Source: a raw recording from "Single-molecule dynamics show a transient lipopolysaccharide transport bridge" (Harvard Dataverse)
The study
The authors film single dye-labelled subunits (LptA, B, C, D or E) of the machinery that carries LPS from the inner to the outer membrane. The bacteria are inferred to be live Escherichia coli. Fast recordings (0.1 s per frame) are for tracking; slower ones are for spot lifetimes. Other sets involve LptC variants, an LptC-LptA fusion or LpxC inhibition, with controls.

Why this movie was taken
It is one of many recordings of each subunit in untreated cells, made for tracking. Grey shows labelled LptD, the outer-membrane barrel; tag and exact dye are unknown. Cell outlines are not shown. TIRF lights only the side of each cell next to the coverslip. One panel: 150 consecutive frames, 0.10 s apart, 0 to 14.9 s, the start of a 60 s recording. The field is a 30.7 µm square crop, 0.080 µm per pixel after 2x enlargement. No stimulus is recorded. Frames are lightly smoothed and background-subtracted, with fixed contrast (brightest objects saturate) and no drift or bleach correction. Spots are diffraction-limited and can vanish by bleaching, blinking or leaving the lit zone; some may be dye stuck to the glass.

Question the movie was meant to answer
How, if at all, do individual labelled LptD spots move over time in untreated cells?

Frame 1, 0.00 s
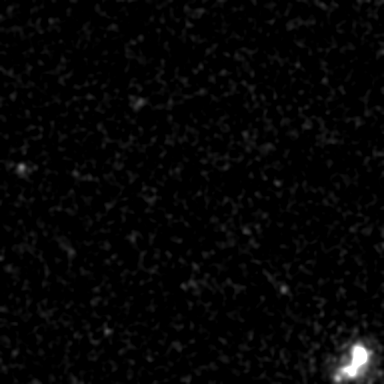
LptD is the exit gate of the LPS transport machine. From other work, an inner-membrane ABC transporter (LptB2FG, with LptC) uses ATP to extract LPS. A bridge of LptA then carries it across the periplasm to LptD, a β-barrel plugged by the lipoprotein LptE, which releases LPS into the outer leaflet. LptD therefore has two possible restraints: its docking to the bridge, and the crowded outer membrane itself, where other barrel proteins generally diffuse slowly and within small confines. Tracking single LptD molecules asks how far they actually wander; slow movement alone would not tell these restraints apart.

At this instant only a few candidate LptD molecules stand out, as faint, well-separated, diffraction-limited spots barely above the noise. That sparseness suits tracking, because neighbours are unlikely to be confused, and it means most LptD is probably unlabelled, dark or outside the TIRF zone. The saturated, lobed object near the lower right edge, roughly 3 µm long, is far too bright for one molecule; it may be a heavily labelled or damaged cell, or an aggregate of dye. Without outlines, no spot can be assigned to a cell, some may be dye on glass, and one frame cannot reveal mobility.

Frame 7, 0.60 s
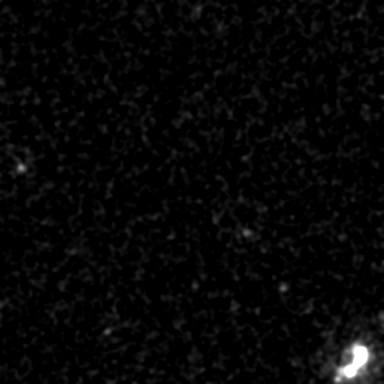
The candidate LptD molecules stay essentially where they were for 0.6 s. The four clearest persistent spots, including the one near the left edge and the one nearest the saturated object, return to the same places to within about 0.1 µm, roughly the localisation error expected for spots this dim. For comparison, a protein diffusing freely at 0.1 µm²/s, typical of many inner-membrane proteins, would wander about 0.5 µm in this time, which should be visible. That fits a barrel held in the crowded outer membrane, docked to a bridge, or both, but dye stuck to glass would look just as still.

The spot near the field's centre is lost at 0.30 s and back in place at 0.40 s, so its dye probably blinked or dipped into noise; this is not evidence of LptD leaving and returning. The faint patch in the upper left fades out by 0.60 s, with bleaching, blinking and departure all possible.

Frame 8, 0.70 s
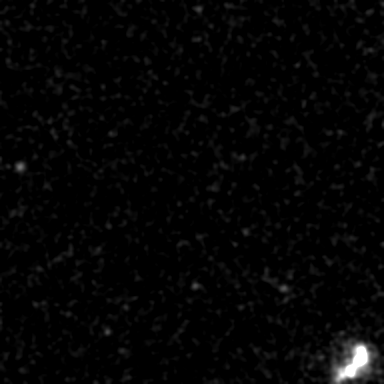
The candidate LptD molecules show no clear displacement in this 0.1 s. The four persistent spots reappear within roughly 0.05 to 0.15 µm of their previous positions, and the small offsets point in different directions. That is what localisation error on dim dyes would give, with no sign of stage drift or shared cell movement. A single step is a weak test, since even a protein diffusing at 0.1 µm²/s would typically shift only about 0.2 µm. The evidence for restraint lies in the spots still holding place after 0.7 s.

The spot near the field's centre dims without leaving its site, while a fifth candidate, left of the spot nearest the saturated object, brightens where a faint signal already stood. Fluctuating dye emission, or noise, explains both better than LptD departing or arriving. Membrane confinement, bridge docking and glass-bound dye remain unseparated.

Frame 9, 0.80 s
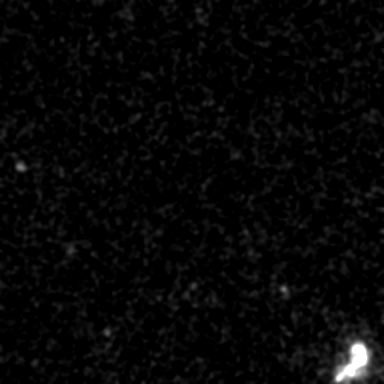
The clearest candidate LptD molecules still hold their sites. The spot near the left edge, the one nearest the saturated object and the one toward the lower left all reappear within about 0.1 µm. This extends the case for restraint to 0.8 s, but a membrane-held barrel and dye stuck to glass would still look alike. The faint extension beside the spot nearest the saturated object is close to noise, so it is not evidence of a step.

The spot near the field's centre is now almost lost, and the fifth candidate has faded back close to background. Both fit fluctuating dye emission better than LptD leaving. A dim patch left of centre is too weak to call an arrival.

The saturated object changes shape, its upper lobe shifting or widening by roughly 0.2 to 0.3 µm while nearby spots stay put. That rules against stage drift; it is probably a loosely attached cell or aggregate wobbling, not LptD diffusion.

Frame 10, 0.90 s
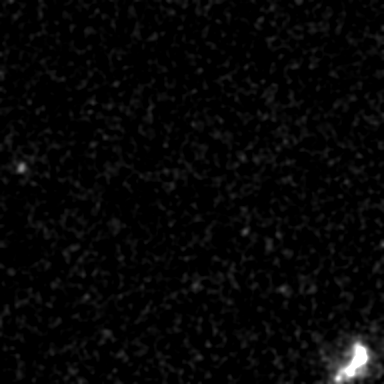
The brightest candidate LptD molecule, near the left edge, again reappears within about 0.1 µm of its site, so its restraint now extends to 0.9 s. The spot nearest the saturated object dims and blurs around the same place. The one toward the lower left is nearly lost in noise, so its apparent shift of under 0.2 µm says nothing about mobility. This fading without departure fits unsteady dye emission, and neither outer-membrane confinement, bridge docking nor glass-bound dye is favoured.

The candidate just below and right of the field's centre, which had dimmed almost to nothing at 0.80 s, brightens again within about 0.1 µm of its old site. It has now faded and recovered twice at one place, so a blinking dye on a stationary molecule is a better account than noise or LptD leaving and returning.

The saturated object's upper lobe narrows again, by roughly 0.3 µm on its left side, while its base stays put. Last frame's widening was therefore a reversible fluctuation, probably wobble of a loosely held cell or aggregate or flickering of its many dyes.

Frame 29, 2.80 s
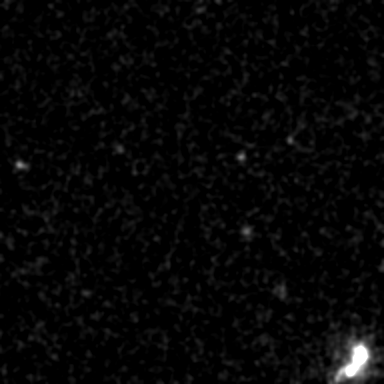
The clearest candidate LptD molecules remain confined, now for 2.8 s. The brightest, near the left edge, wanders by roughly 0.25 µm, whereas free diffusion at 0.1 µm²/s would typically carry it about 0.9 µm in the last 1.9 s alone. Its mean-square displacement nevertheless doubles between 0.1 and 1 s, from about 0.010 to 0.022 µm², while that of the dimmer spot nearest the saturated object stays flat near 0.010 µm². Its image is also broader than a single point, so slow local movement or two flickering, overlapping emitters is likely. The spot nearest the saturated object vanishes at 2.20 s and is back within about 0.1 µm by 2.50 s; its dye probably blinked. Its present blur and 0.3 µm offset are too uncertain to call a step.

The spot just below and right of centre recurs at one site throughout. The fifth candidate goes dark abruptly at 1.40 s, as a bleaching or blinking dye would.

Three compact spots now stand out across the upper half. The middle one has flickered at its site since about 2.6 s and the right-hand one since 2.3 s, which is too consistent for noise. Another spot above and right of centre flares at 1.60 s and is lost after 1.70 s, perhaps a dye briefly touching the glass. Outer-membrane crowding, bridge docking and glass-bound dye remain unseparated.

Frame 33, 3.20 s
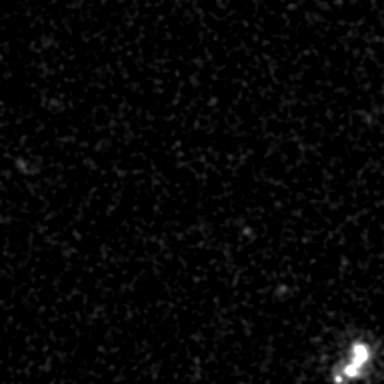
The three persistent candidate LptD molecules stay confined through 3.2 s. The spots near the left edge and just below and right of centre keep within roughly 0.15 µm of their recent sites. The one nearest the saturated object returns at 2.90 s from its blurred 0.3 µm offset and then holds within about 0.15 µm for four frames, so that offset was probably localisation error rather than a step.

Of the three newer candidates in the upper half, the middle one, the nearest to centre, recurs at one site through 3.10 s, too consistently for noise, and is lost at 3.20 s. The other two are not convincingly seen after 2.80 s. Blinking, bleaching or departure from the lit zone remain possible for both, and noise only for the left-hand one, since the right-hand one had already recurred at its site.

The saturated object's lower tail alternates between a smear and a knob, standing out as a separate bright spot at 3.20 s. This is probably wobble or flickering dye, not release of material. Outer-membrane crowding, bridge docking and glass-bound dye are still unseparated.

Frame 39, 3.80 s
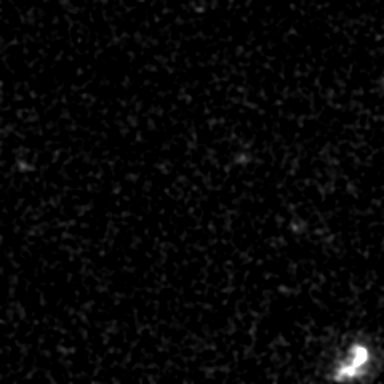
The persistent candidate LptD molecules stay confined through 3.8 s. The one nearest the saturated object holds within about 0.1 µm until it fades at 3.80 s, and the one near the left edge keeps its site.

Above and right of centre, a spot shines at 3.30–3.40 s, is not clearly seen for two frames, then returns to the same place. It is probably the middle candidate lost at 3.20 s, which favours blinking over bleaching or departure. The spot just below and right of centre is last seen, faintly, at 3.30 s; its cause is unresolved.

Farther right, one spot switches on at 3.50 s and another becomes bright about 2 µm to its left by 3.70 s, which looks like a jump. That would require diffusion near 10 µm²/s, implausible for an outer-membrane barrel. The new site is already faintly lit at 3.60 s, and the first site keeps glowing at about half its brightness at 3.70 and 3.80 s, so both emit together and these are two separate emitters. Tracking software could wrongly link them. Glass-bound dye remains possible.

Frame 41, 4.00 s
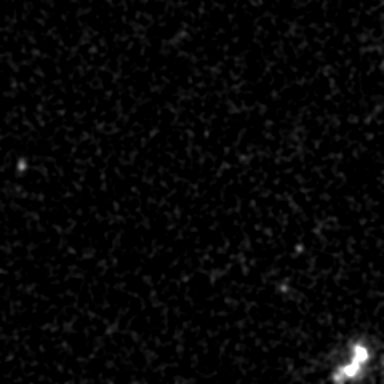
The LptD candidate nearest the saturated object is still at its site: the fading at 3.80 s reversed, and it shines again at 3.90 and 4.00 s within about 0.1 µm. The one near the left edge brightens without clear displacement, and the one above and right of centre dims in place to a trace. Confinement therefore extends to 4.0 s, with dye emission varying from frame to frame.

The left-hand of the two emitters to the right of centre behaves differently. It sits still from 3.70 to 3.90 s, then is gone at 4.00 s as another of similar brightness appears about 1.7 µm below, where no clear trace stood before. Its right-hand neighbour still glows faintly in place. One molecule making that step would need a diffusion coefficient near 7.5 µm²/s, far too fast for an outer-membrane barrel. Two emitters switching, as in the previous case, remains my preferred reading. Here, though, the two sites are never lit together, so free dye or stray protein hopping between sites on glass is a real alternative.

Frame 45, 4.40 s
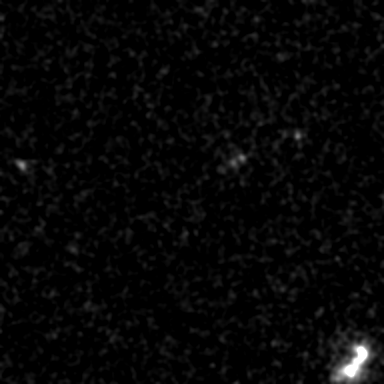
The LptD candidate near the left edge still returns to within about 0.1 µm of its site, extending confinement to 4.4 s. The one nearest the saturated object holds through 4.20 s, disappears at 4.30 s and shows at most a trace at 4.40 s, so blinking, bleaching and noise remain open.

The candidate above and right of centre recovers at 4.10 s and keeps its site through 4.40 s, supporting blinking. A second peak now stands about 0.8 µm from it, within a faint patch nearly 2 µm long. Two emitters in one cell could produce this, and so could one mobile emitter blurred during exposure. A weaker companion at 4.20 s lay elsewhere, so no track links them.

Farther right, another spot brightens where a trace stood at 4.30 s, which favours dye switching on over LptD arriving from afar. The spot at the end of the second apparent jump is lost by 4.10 s without a traceable next step, so that handover remains unresolved.

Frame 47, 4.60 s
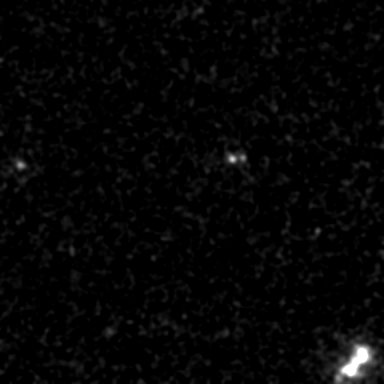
The LptD candidate above and right of centre is now clearly one of two neighbouring emitters. Two peaks stay resolved at 4.50 and 4.60 s, about 0.8 to 0.9 µm apart, and the left-hand one is distinctly brighter by 4.60 s. This makes one mobile emitter blurred during exposure, which I left open at 4.40 s, unlikely. That spacing would fit within one *E. coli* cell, but separate cells or dye on glass are possible too.

The right-hand emitter keeps its site within about 0.15 µm. The left-hand peak shifts by roughly 0.3 µm in 0.2 s, mostly while dim and poorly defined, so this could be slow LptD movement or simply localisation error.

The candidate near the left edge stays within about 0.1 µm of its site, extending confinement to 4.6 s. The spot farther right is gone by 4.50 s, with blinking, bleaching or departure unresolved. The candidate nearest the saturated object has not clearly returned.

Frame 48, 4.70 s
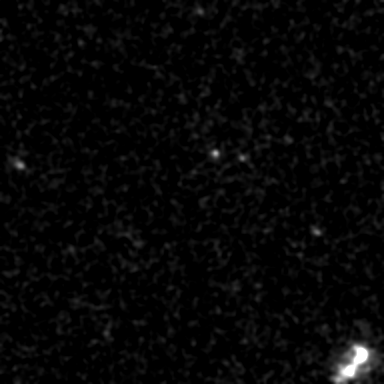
The left-hand member of the neighbouring pair is lost from its site, and a compact spot of similar brightness appears about 1.4 µm farther left, where at most a faint trace stood at 4.60 s. The right-hand emitter stays within about 0.1 µm, so drift or whole-field movement cannot explain this. As one molecule, that step implies a diffusion coefficient near 5 µm²/s, too fast for an outer-membrane barrel, and continuous motion at that rate should smear the spot during exposure. Two emitters switching remains possible. However, apart from the left-edge candidate these are the two brightest spots so far, and they stand in consecutive frames, never together. Free dye or stray protein that hops and pauses, probably on glass, therefore deserves equal weight.

The candidate near the left edge stays confined within about 0.1 µm. Well above the saturated object, a spot brightens where a weaker one stood at 4.60 s. It occupies the site that switched on at 3.50 s, so that emitter has recovered in place, which favours blinking over bleaching. The candidate nearest the saturated object, more than 5 µm away from it, has not clearly returned.

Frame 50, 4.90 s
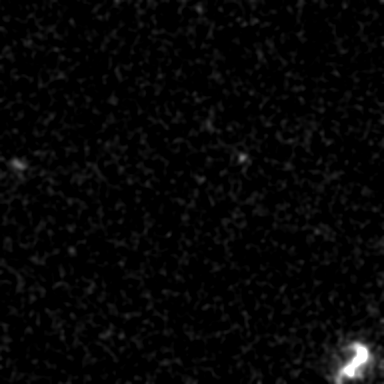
The apparent fast mover does not keep travelling. The emitter that appeared at 4.70 s left of the confined pair member is at nearly the same site at 4.80 s, within about 0.1 to 0.2 µm, but dimmer and elongated. By 4.90 s it is lost with no traceable next step. Steady diffusion near 5 µm²/s would typically carry it another 1.4 µm per frame, so this pause argues against one continuously mobile LptD. A separate dye switching on and off fits, as does a molecule that sticks briefly to glass and then leaves or goes dark.

The right-hand pair member holds within about 0.1 µm through 4.90 s, and the candidate near the left edge within about 0.2 µm, so the restraint persists. The emitter well above the saturated object fades in place to a weak spot. To the right of the pair, a spot brightens at 4.80 s at the site seen at 2.80 s, about 0.8 µm from where another shone at 4.40 s, and fades by 4.90 s. Unsteady dye emission is more likely than movement, but loss from the lit zone remains possible.

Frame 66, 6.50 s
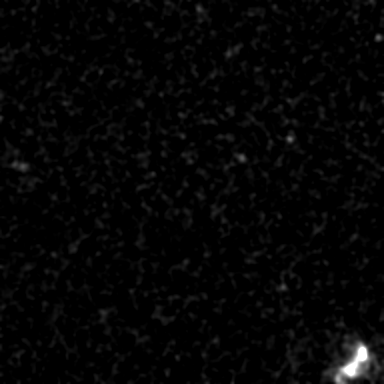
The LptD candidate near the left edge now proves to be two emitters. One sits where the right side of the spot has been all along; the other lies about 0.5 to 0.65 µm to its left, and by 6.50 s the two stand apart. Fitted together from earlier frames, the left member was within about 0.3 to 0.4 µm of its neighbour until about 4.4 s. It therefore probably moved a few tenths of a micrometre, at a diffusion coefficient near 0.01 µm²/s, which is within the range reported for other outer-membrane barrels [PMC4684144]; a third emitter switching on is possible. The former pair's right-hand member dims and recovers repeatedly, yet returns to within about 0.1 to 0.2 µm of its site, whereas free diffusion at 0.1 µm²/s would typically carry it about 0.8 µm in these 1.6 s.

An emitter near the upper right edge switches on clearly at 5.80 s and keeps its site. Another, right of the surviving pair member, returns to its 4.80 s site at 6.20–6.50 s, and the one well above the saturated object returns at 6.30 s. Dye recovery explains these better than arrival.

The candidate nearest the saturated object flickers weakly at its own site at 6.30 and 6.50 s, so it was not simply bleached. Stillness remains compatible with outer-membrane confinement, bridge docking or glass-bound dye.

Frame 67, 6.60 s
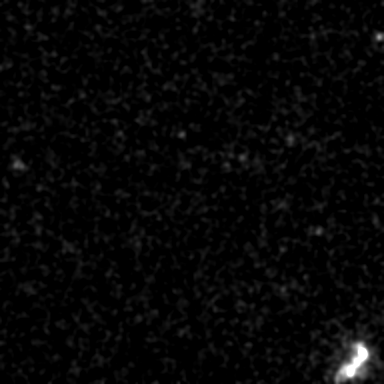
The visible LptD candidates keep their sites over this 0.1 s while their dyes vary in output. The emitter near the upper right edge brightens within about 0.1 µm of its position. The surviving pair member and its neighbour to the right both dim in place, each within about 0.15 µm. Opposite brightness changes in the same interval argue against a shift in focus or illumination across the field, and favour independent dye fluctuation or noise.

The two emitters near the left edge trade brightness: the right one was stronger at 6.50 s and the left one is stronger now. Their merged image would appear to step by about 0.5 µm if followed as one peak, although neither molecule need have moved that far.

Two compact spots brighten, one left of the pair member and one well above the saturated object, each at a site where it had shone or left a trace before. Dye recovery explains them better than LptD arriving from afar. No rapid handover is evident, and restraint by membrane, bridge or glass remains unseparated.

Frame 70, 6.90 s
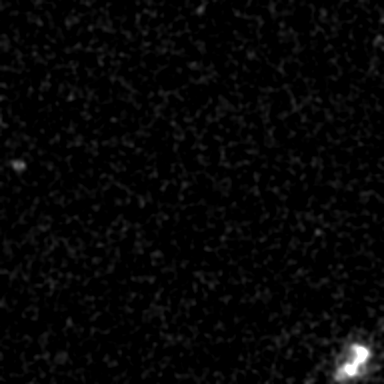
The LptD candidates give no sign of sustained travel over these 0.3 s, although several dim or go dark. Near the left edge both emitters shine, and at 6.90 s they are resolved as two peaks about 0.5 µm apart, each within about 0.2 µm of its recent site. The surviving pair member is still in place at 6.70 s but lost afterwards. The emitter near the upper right edge dims at its site and is still there, within about 0.15 µm, at 6.90 s. Because the left-edge emitters and the saturated object persist, a general loss of focus is unlikely; blinking, bleaching or departure could explain each loss.

The candidate well above the saturated object recurs within about 0.15 µm, fading at 6.80 s and partly recovering. Below and left of it, a spot brightens at 6.70 s and is gone by 6.80 s. It lies within about 0.1 µm of the candidate nearest the saturated object, which was last bright at 4.20 s, so that molecule most probably stayed put through a long, flickering dark spell. That argues against bleaching in this case, though a second molecule landing on the same spot cannot be excluded.

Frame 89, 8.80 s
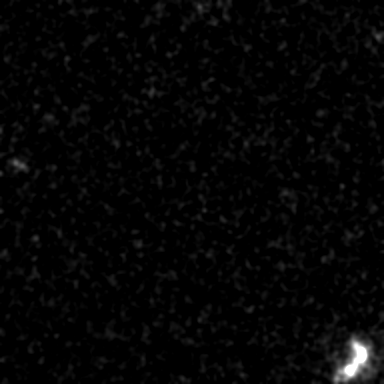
The two LptD candidates near the left edge both remain restrained through 8.8 s. They are plainly separate at 7.00, 7.20 and 8.80 s, roughly 0.6 µm apart, and each fluctuates independently. The right-hand one keeps its site within about 0.1 µm; the left-hand one averages within about 0.2 µm of one place, whereas diffusion at 0.1 µm²/s would typically carry it about 0.9 µm in these 1.9 s. The earlier slow widening of this pair has therefore stopped, as expected if the left-hand molecule reached the limit of a small confined zone, or if a stationary emitter had simply taken over. That spacing would fit within one cell or one outer-membrane protein island, but also two dyes on glass.

The emitter near the upper right edge keeps within about 0.15 µm of one site, dipping to noise only at 7.30 s. A dimmer one left of the former pair recurs at a fixed site until about 8.0 s.

The candidate well above the saturated object is last glimpsed at 7.1 s, and the former pair member has not clearly returned. Bleaching probably contributes to these losses, but long dark states or departure remain possible. Membrane, bridge and glass restraint are still unseparated.

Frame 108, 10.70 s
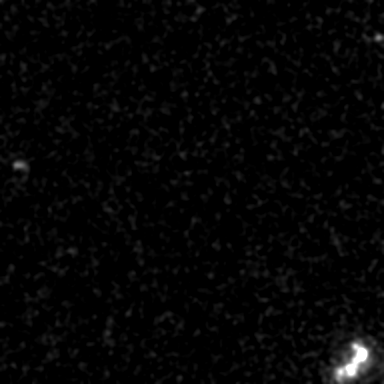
The longest-lived LptD candidates remain restrained through 10.7 s. The two emitters near the left edge dim from about 8.9 s, flicker unequally, and both shine again at 10.7 s, when their merged image is elongated. Each is within about 0.2 µm of its 8.8 s site, where diffusion at 0.1 µm²/s would typically have carried it about 0.9 µm. The emitter near the upper right edge also dims and brightens without measurable travel. These recoveries favour fluctuating emission over permanent bleaching or departure.

Close to the field's centre, just below and right of it, a spot appears at about 9.2 s, keeps within about 0.15 µm through 10.1 s, and is lost at 10.2 s. It lies about 3.6 µm from the candidate that disappeared after 3.30 s, so it is a different emitter rather than that one recovering. Toward the lower left, the candidate seen in the first second shines again at 9.7 s at its old site. No rapid handover is evident. Such stable sites fit LptD held by membrane or bridge, but equally dye fixed to glass.

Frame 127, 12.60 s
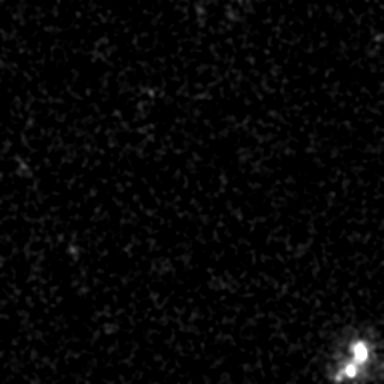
The left-hand of the two LptD candidates near the left edge goes dark at about 11.5 s and has not returned by 12.6 s, as expected if its dye bleached, although a long dark state or departure is possible. The right-hand one dims but stays within about 0.15 µm of its site, including at 12.0 s, so one neighbour is lost while the other remains in the lit zone. The emitter near the upper right edge also persists weakly in place, and a dim one at the left of the field brightens over its earlier site at 12.6 s. The candidate nearest the saturated object shines again within about 0.1 µm of its site at 11.2 s.

Near the upper edge, right of centre, a new emitter switches on between 11.0 and 11.1 s with no earlier trace, and then holds within about 0.15 µm through 12.6 s. No spot is seen sliding in, so recovery from a dark state or direct entry into the lit zone is more likely than LptD travelling along the membrane.

The saturated object now resolves into two bright bodies, sustained from about 11.1 s, whose centres barely move. Uneven bleaching or dimming of the material between them, or a slight change in its depth, is likely; this is far too fast to be cell division. Membrane, bridge and glass restraint remain unseparated.

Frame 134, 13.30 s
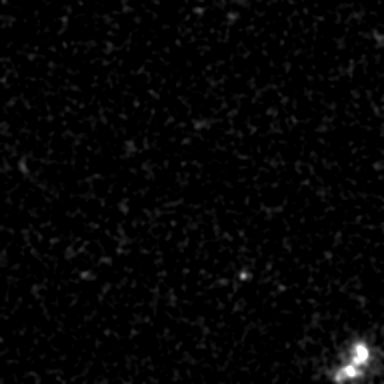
A newly visible LptD candidate, between the field's centre and the saturated object, switches on and stays put. It is faint at 12.8 s, then doubles in brightness to become the brightest isolated spot at 13.3 s, always within about 0.15 µm, whereas diffusion at 0.1 µm²/s would typically carry it about 0.45 µm in 0.5 s. Recovery from a dark state is likely, although entry into the lit zone is possible; LptD sliding in from a neighbouring position is not seen.

The lower-left signal appears to jump about 2 µm at 12.7 s, but the new site then recurs through 13.3 s, and faint traces stand at both sites at 12.7 and 13.2 s. Two separate emitters therefore explain this handover best. This supports the switching reading here without settling the abrupt handovers at 4.0 and 4.7 s.

The candidates near the left and upper edges flicker within about 0.2 µm of their sites. Membrane, bridge and glass restraint remain unseparated.

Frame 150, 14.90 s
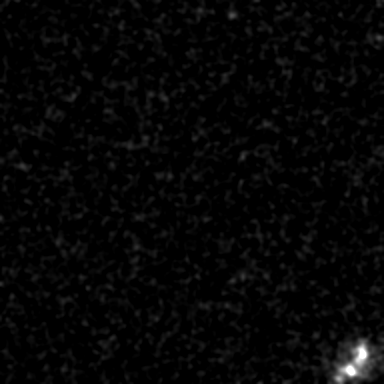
The LptD candidate between the field's centre and the saturated object gives the movie's tightest evidence of restraint, because its bright dye can be located precisely. Its position scatters by only 0.02 to 0.03 µm along each axis from 13.3 to 14.6 s, and its mean-square displacement does not grow with time, whereas diffusion at 0.1 µm²/s would typically carry it about 0.7 µm and even 0.01 µm²/s about 0.2 µm. It is held nearly still at this resolution, by membrane, bridge or glass.

This candidate peaks at 13.8 s, is still bright at 14.6 s, and drops within one frame, at 14.7 s, to about a third of its brightness at the same place, close to its level before 13.3 s. A step down with a residue suggests one of two or more dyes going dark, or one dye falling into a dimmer state, rather than departure. The two lower-left emitters fade gradually after 13.6 s.

The right-hand candidate near the left edge flickers out and returns, still faintly at its site at 14.9 s, so its confinement probably spans the whole sequence. Those near the upper and upper right edges also persist in place, arguing against focus loss. Visible LptD candidates thus show little sustained movement, but membrane, bridge and glass restraint remain unseparated.

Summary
From other work, LptD, plugged by LptE, is the outer-membrane gate that receives LPS along the LptA bridge from the ATP-driven LptB2FG-C extractor and inserts it into the outer leaflet; it gathers in islands in the E. coli outer membrane [PMC11912417]. The movie shows only sparse candidate LptD molecules, not LPS transport or the bridge.

The longest-lived signal, near the left edge, is two emitters. One stays near a fixed site to 14.9 s; the other, 0.3–0.4 µm or less from it at first, stands 0.5–0.7 µm away from about 5 s and goes dark near 11.5 s. The candidate above and right of centre held its site from about 2.6 to 6.7 s through several dark intervals, with a neighbour beside it at 4.4–4.6 s. Of three apparent jumps of 1.4–2 µm between 3.6 and 4.7 s, the first was two emitters lit together; the other two remain unexplained and led to no onward travel. A new emitter near the upper edge switched on at 11.1 s and stayed. Late on, a bright candidate scattered by only 0.02–0.03 µm from 13.3 to 14.6 s. The saturated object dimmed into two main bodies, consistent with bleaching.

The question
Partly answered. Most persistent LptD candidates do not measurably move. The one nearest the saturated object scatters by about 0.05 µm per axis over 0–4.2 s, and the bright one at 13.3–14.6 s by half that; in neither does displacement grow with time, so this is mostly localisation error. Diffusion at 0.01 µm²/s, near values reported for other barrels [PMC4684144], would carry a molecule about 0.4 µm in 4.2 s. The exception is the left-edge pair, which widens between about 4 and 7 s and may show slow local movement.

Crowding in the outer membrane, docking to the bridge and dye stuck to glass would all look alike here, and immobile stuck dye is a known artefact of such tracking [PMC3774629]. In a sister LptD recording that has cell outlines, 41 of 75 spot sites lie more than 0.5 µm from any cell, most of them brief; of the 11 lasting at least 2 s, 9 lie on or beside cells. Some spots here are therefore probably not in cells. Fast molecules would also blur and be missed.

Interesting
1. The left-edge signal splits: its image is single but broad at 0.00 s and two peaks at 7.00 and 8.80 s, while other sites do not drift. Slow LptD movement within a small zone, or emitters switching at fixed sites, could explain it. I am confident of the two emitters, less so of the movement. Brighter dyes and cell outlines would decide.

2. Candidates recur at the same sites after dark intervals: the one nearest the saturated object returns at 6.70 and 11.20 s, and one well above it at 4.70, 6.30 and 6.90 s. This could be long-lived LptD with blinking dye, or repeated exchange at one place. I favour blinking. Compare dark times at different laser powers and with fixed cells.

3. Two emitters stand about 0.9 µm apart at 4.60 s, and the brighter one is lost as an equally compact spot appears 1.4 µm away at 4.70 s. These are unusually bright and never lit together, so one molecule hopping on glass is as likely as independent switching; rapid LptD diffusion is unlikely. Confidence in the cause is low. Faster frames and unlabelled-cell or dye-only controls would help.

4. The saturated object stays in place but dims unevenly into two main bodies, from about 11.1 s. It could be a damaged cell or an aggregate. Brightfield imaging and a membrane-permeability stain would test it.

